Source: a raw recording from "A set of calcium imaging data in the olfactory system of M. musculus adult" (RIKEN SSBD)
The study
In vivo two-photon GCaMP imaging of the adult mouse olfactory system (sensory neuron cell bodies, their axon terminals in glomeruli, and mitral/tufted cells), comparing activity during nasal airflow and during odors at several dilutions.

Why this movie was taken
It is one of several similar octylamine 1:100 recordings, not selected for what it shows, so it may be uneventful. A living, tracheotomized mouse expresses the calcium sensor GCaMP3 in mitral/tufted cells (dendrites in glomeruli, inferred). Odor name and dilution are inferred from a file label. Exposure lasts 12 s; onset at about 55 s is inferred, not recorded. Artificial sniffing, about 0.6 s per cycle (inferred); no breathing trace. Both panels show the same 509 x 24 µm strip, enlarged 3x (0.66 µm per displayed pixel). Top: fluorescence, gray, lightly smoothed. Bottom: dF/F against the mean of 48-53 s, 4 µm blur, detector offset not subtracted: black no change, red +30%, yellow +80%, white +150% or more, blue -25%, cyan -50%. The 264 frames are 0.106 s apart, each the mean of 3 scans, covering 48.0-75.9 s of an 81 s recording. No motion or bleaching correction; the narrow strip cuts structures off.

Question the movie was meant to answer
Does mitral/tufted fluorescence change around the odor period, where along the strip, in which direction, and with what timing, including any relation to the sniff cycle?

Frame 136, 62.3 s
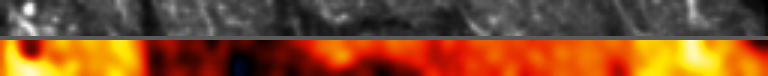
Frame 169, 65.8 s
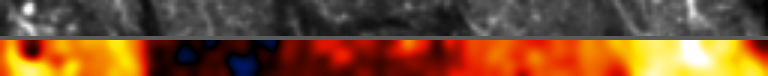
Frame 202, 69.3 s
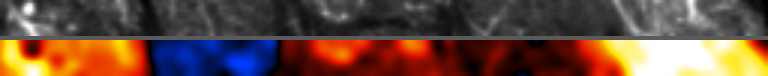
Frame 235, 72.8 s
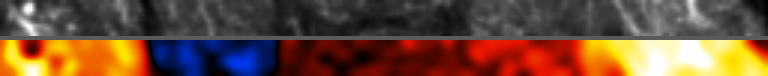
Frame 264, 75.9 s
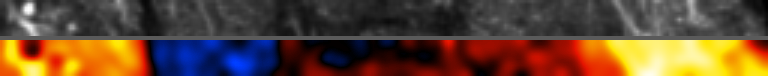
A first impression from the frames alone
Adjacent glomeruli switch in opposite directions within about 0.7 s at the probable odor offset. Seen: at 67.5-68.2 s the far-strip glomerulus drops from about 45-65% to about 10%, its immediate neighbour jumps to the display ceiling, and the distant first glomerulus falls below its mean. The earlier summary reports the same switch in three sibling trials. Inference: reciprocal inhibition between neighbours might make a small change of input flip which one dominates, or each might have a receptor-specific offset response. A valve-related airflow change remains possible, and it would be expected to act strongly on the airflow-sensitive glomeruli, as seen here.

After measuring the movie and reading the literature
One odor patch brightens when its neighbours fall
About 12 seconds after a mouse's odor response began, when the odor probably stopped, one patch of smell-relay cells got brighter just as a neighbouring and a distant patch dimmed, in all four recordings of one strip, and smaller opposite swings were already present with the artificial sniffs.

The first reader saw one glomerulus brighten while two others fell near 67.5 s. That is real in 4 of 4 movies of one strip, for one rising and two falling glomeruli. In the main movie, without clipping, the far-strip glomerulus (G4) falls from 107% to 18%, G2 from +11% to -24%, and the end glomerulus (G5) rises from 284% to 357%. No comparable step occurs in these three glomeruli at other tested times. 'Jumps to the ceiling' is too strong, since G5 was already bright.

What was not testable comes first: there is no blank valve switch, no other odor duration, no sensory-terminal movie and no unaveraged scan. The step follows the jittered response onset by 11.99-12.10 s, which with a stated 12 s exposure makes odor offset very probable. It does not separate odor removal from a small valve-linked flow change, although G4 keeps a sniff rhythm at about two thirds of its former size, so airflow did not stop.

Could processing have made it? Three-scan averaging and smoothing blur order and timing, so the onset sequence is unresolved, and the strip cuts glomeruli off. They cannot give opposite signs across one anatomical boundary with shifts under half a displayed pixel, and every column block agrees in sign. Normalisation does not matter either, since raw differences show it.

The addition is what precedes the step. During odor G5 swings 136-151 degrees from G4. Dips recur each sniff (9 per trial counted), yet the dip due after offset is missing in 4 of 4, and G5 rises strictly for 0.85-0.95 s against at most 0.42 s before. I read this as release from odor-sniff suppression; the suppression itself is inferred.

Several measurements limit that reading. G5's swing size is unrelated, cycle by cycle, to any recorded glomerulus (r -0.02 to 0.24, 32 cycles), so no recorded glomerulus is shown to drive it. G3 shares G5's phase but falls at offset and rebounds 1.5 s later, so phase is no general predictor. The dominance flip fares worse: G4 and G5 climb together for nine seconds, and larger G4 falls do not bring larger G5 rises (n = 4). Relief of receptor-neuron block as concentration falls remains a serious alternative.

The record has no paper text and the source paper was not found. The nearest paper opened, PMC8474650, already reports off responses in mitral/tufted glomeruli beside ordinary ones. What is left is the simultaneous opposite step of neighbours, foreshadowed within sniffs: a clean new case of a known kind, in one strip and one odor.

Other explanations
1. Reciprocal inhibition flipping dominance between G4 and G5 (the reader's): about 7%. For: adjacency, near-opposite sniff phase, opposite step, opposite slow drift after offset (r -0.48 to -0.94). Against: both climb together at 2-11 s (r 0.95-1.00; shared trends, so weak); cycle sizes unrelated (r -0.02, n = 32); the trial with the largest G4 fall has the smallest G5 rise (n = 4, weak); G2, about 300 um from G5, falls too.
2. Relief of receptor-neuron depolarization block or antagonism as concentration falls: about 25%. For: G5 rise and G3 rebound as odor leaves, high nominal concentration. Within-sniff dips would fit as well. Against: nothing decisive; needs terminal imaging.
3. G5 or other glomeruli having their own receptor-specific or bulbar offset excitation, unrelated to the sniff dips: about 8%. Not separable from release here.
4. Valve-related airflow change: about 8%. For: pre-odor airflow-modulated G2 and G4 are hit hard, and G4 modulation is 0.07 at 12.6-15 s against 0.10-0.12 before odor. Against: G4 keeps its sniff rhythm, so airflow did not stop; G5 was barely modulated before odor yet steps strongly. A brief or small flow change is not excluded, and no blank exists.
5. Motion, focus, light spread, or fixed recording-time artefact: about 2%.

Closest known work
NEAREST: PMC8474650 (passages read): two-photon mitral/tufted glomeruli; 28/500 measurements show on and off responses, 2/500 off only, 9/500 suppressed, each in a trial where another glomerulus showed an ordinary ON response; such dynamics were not seen in receptor input. Same: OFF rises in M/T glomeruli beside ON glomeruli. Left as new: a simultaneous opposite step of two adjacent glomeruli in 4/4 trials, and opposite sniff-phase swings before it.
PMC6397952 (passages read): M/T units selective for concentration change; 46/49 raise firing for increases and lower it for decreases. Same: fast response to falling concentration. Differs: spikes, two-fold steps; a rise on decrease, as in G5, is the rare sign.
PMC4219419 (passages read): mitral cells occasionally show off-responses and persistent rises during long odor; none in almost 1000 external tufted pairs. No paired opposite neighbours in passages read.
PMC3578271 (passages read): juxtaglomerular OFF cells whose latency follows odor duration; interneuron-layer cell bodies.
PMC6597857 (passages read): inhalation-linked suppression in some mitral and tufted cells with artificial inhalation; no offset link in passages read.
PMC11908152 (passages read): M/T glomeruli that respond less at higher concentration; could permit a rise as concentration falls; offset not treated in passages read.
PMC3610170 (passages read): apparent offset responses from sniff bursts in awake mice; here the rhythm was regular.
PMC7335155 (abstract only): receptor antagonism is widespread; supports rival 2.

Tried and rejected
Display clipping as cause of the G5 jump (unclipped gray rises too). Motion and light spread. Airflow stop. Ordering of G4 and G5 (unresolved). Winner-take-all. A general rule that sniff phase predicts the offset sign (G3 breaks it; withdrawn). Cycle-by-cycle coupling of G5 dips to G1-G4 (none found). An earlier rise length of up to 1.5 s used a tolerance that counted the plateau; the strict figure is 0.85-0.95 s. First script failed on an import.

